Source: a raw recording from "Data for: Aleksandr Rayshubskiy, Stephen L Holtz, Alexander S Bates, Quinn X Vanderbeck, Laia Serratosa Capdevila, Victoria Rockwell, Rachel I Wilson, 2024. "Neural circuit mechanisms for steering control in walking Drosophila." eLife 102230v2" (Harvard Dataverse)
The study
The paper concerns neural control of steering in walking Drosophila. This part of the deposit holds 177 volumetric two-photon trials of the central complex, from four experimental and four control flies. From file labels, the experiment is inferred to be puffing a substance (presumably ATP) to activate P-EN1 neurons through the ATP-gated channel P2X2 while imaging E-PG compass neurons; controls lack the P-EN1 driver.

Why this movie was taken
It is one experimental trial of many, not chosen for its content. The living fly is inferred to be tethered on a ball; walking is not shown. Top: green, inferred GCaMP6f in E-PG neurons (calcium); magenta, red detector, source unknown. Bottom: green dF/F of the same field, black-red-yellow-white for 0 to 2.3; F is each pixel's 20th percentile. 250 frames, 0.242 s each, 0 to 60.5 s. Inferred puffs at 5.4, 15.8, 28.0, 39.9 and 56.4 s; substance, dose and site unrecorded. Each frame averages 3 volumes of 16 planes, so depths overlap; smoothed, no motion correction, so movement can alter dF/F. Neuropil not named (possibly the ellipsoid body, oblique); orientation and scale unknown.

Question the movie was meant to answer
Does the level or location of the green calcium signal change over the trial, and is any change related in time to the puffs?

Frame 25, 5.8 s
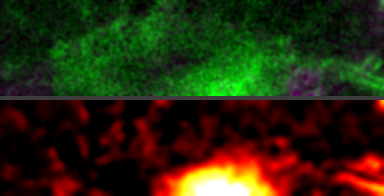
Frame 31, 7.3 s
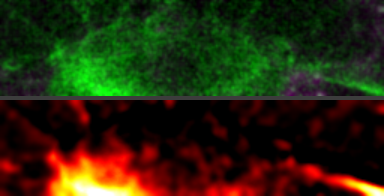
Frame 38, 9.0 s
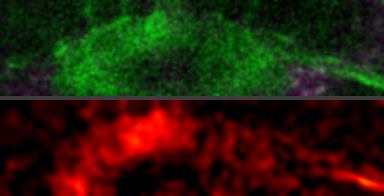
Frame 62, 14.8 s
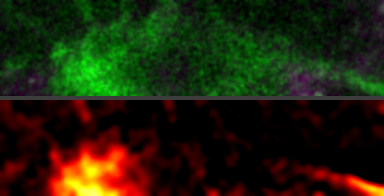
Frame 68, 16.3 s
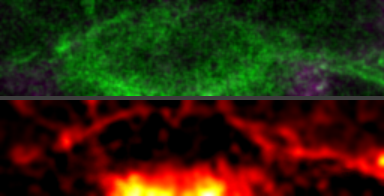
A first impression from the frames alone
After all five puffs the displaced bump comes back to roughly the sector it held before the puff. Frames: puffs 1 and 3 begin with a crown bump, and the crown leads again at 9.0 s and about 31.8-32.8 s. Puffs 2, 4 and 5 begin near the first limb or its base, which leads again at about 20.4-20.7, 43.5 and 58.6 s. The notes treat the opposite-to-first-limb handover and the crown return as different outcomes; sorted by start, both look like one rule, return to the pre-puff position after about 2-5 s. Inference: the fly may store a goal heading outside the E-PG ring and turn to cancel the imposed error, or external cues may re-anchor the compass when P-EN1 drive wanes. The return is brief after puffs 1, 2 and 5, and the bump also wanders unprompted, so chance is not excluded.

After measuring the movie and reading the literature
Fly compass signal revisits its starting point after puffs
After each of five puffs moved a fly's internal compass signal toward one side, the signal came back close to where it had started, lingering after only 3 or 4 of them, which is not clearly more than wandering would give and is a kind of return the source paper already reports.

What cannot be tested comes first: the movie has no walking data, so whether a turn toward a goal brings the compass bump back is unknown here. And the test the first reader asked for, closeness to the pre-puff position at 2-5 s compared with other starts, came out null (75 against 81 degrees, p=0.39; pooled over 20 puffs 74.7 against 74.6, p=0.52).

What is seen is narrower. The E-PG bump, the fly's compass reading, is sent by each of five puffs to a similar lower-right place (circular R=0.97; starts vary, R=0.53). Within 2-6 s it approaches within 11 degrees of its start after 5 of 5 puffs, lingers at least 0.48 s after 4 of 5 and at least 0.73 s after 3 of 5. After puffs 1 and 3 it climbs the left limb to the crown, visible by eye. After puff 2 it goes to the right side first. Before puff 4 it was already moving, and landed only 19 degrees from its start. After puff 5 it is near the start only in isolated frames, then departs.

Is this more than wandering? Closest approach favours the true start (6 against 24 degrees, p=0.02, uncorrected; 0.064 without sector normalisation). Lingering returns do not (4/5 against 0.56, p=0.24). Over 20 puffs in four movies from two flies, 15 return; that exceeds time-shifted trains (0.42, p=0.004) but not swapped starts (0.67, p=0.24), and with brightest-sector scoring it exceeds neither (9/20). One control movie gives 3 of 7. Swapping is weak where starts are alike, as in fly 17 trial 6, so these nulls are not disproof.

Cropping of the lower ring, frame averaging and sector scaling could alter which passages count as returns; they could not make the large jumps, and brain shifts are small.

The source paper already holds the result. Its Figure 4 caption describes the jump, the compensatory turn returning the bump to its initial location, and a plot of bump position with returns in many but not all trials. The text gives 40% of trials and infers an internal goal. Methods report a consistent landing place, puffs timed by hand for large jumps, and 35% returns in the few control jumps.

The best reading (about 65%, inference) is a mixture of corrective turns, return to the usual half-ring and chance. Nothing new remains in the observation; the thought that some returns aim at a habitual sector is unexcluded but thinly supported.

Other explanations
1. Every puff is followed by a precise corrective return to the pre-puff heading. For: closest approach p=0.02 in this movie. Against: lingering returns 4/5 or 3/5 not above chance, puff 5 only fleeting, pooled mean distance 74.7 against 74.6 deg (p=0.52). About 12% as sole explanation.
2. Return to a habitual sector, or plain wandering, regardless of start. For: pooled swap tests null; the paper's control flies return in 35% of their few jump trials. Against: main-movie closest approach. The paper, however, reads control returns as goal correction too. About 20%. Puffs timed by hand for large jumps would also cluster the starts opposite the landing.
3. External cues re-anchor the compass: untestable here. About 2%.
4. Projection, averaging or motion artefact. The lower ring is cropped, so phases near 250-290 (including puff 4's start) are uncertain; 3-volume averaging (0.242 s) could blur a passage into a dwell of 1-2 frames; depths overlap; dF/F uses each pixel's own 20th percentile and I equalised sectors, which shifts results. These could make the finer 'return' scores but not the jumps of about 90-170 deg; frame shifts are small (SD about 2 px). About 1% as the whole explanation.

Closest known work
Nearest and opened: PMC12279373, the source paper. Same manipulation, deposit, before-after comparison and goal explanation. It differs in selecting stable trials, reporting 40% rather than every puff, and having ball and DNa02 data. Nothing in the observation remains as new.
PMC10881393 (passages opened): FC2 goal signal compared with EPG heading by PFL3; same goal idea, FC2 stimulation in the passage read.
Green et al. 2019: not found in the searches and not opened; the source paper says it reported the jump and compensatory turn.

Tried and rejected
Mean 2-5 s distance: no effect (p=0.39 main, 0.52 pooled). Return fraction against swapped starts: no effect with 2- or 3-frame dwell, 6 or 9.7 s windows, or brightest-sector scoring (p=0.06-0.83 across main and pooled). Pooled closest approach: p=0.01-0.20 depending on ring centre, sectors and normalisation. Main closest approach: p=0.02-0.06. Time shifts: main p=0.10-0.37 (population vector), pooled 0.004-0.027; brightest sector pooled 0.32-0.59. Per-movie shifts of return fraction, fly 17: p=0.07, 0.36, 0.11; control 0.71. P values uncorrected. Could not be run: ball yaw alignment, no-puff baseline (stripes), full set of trials. The method is validated by visible jumps (median 134 deg over 20 experimental puffs).

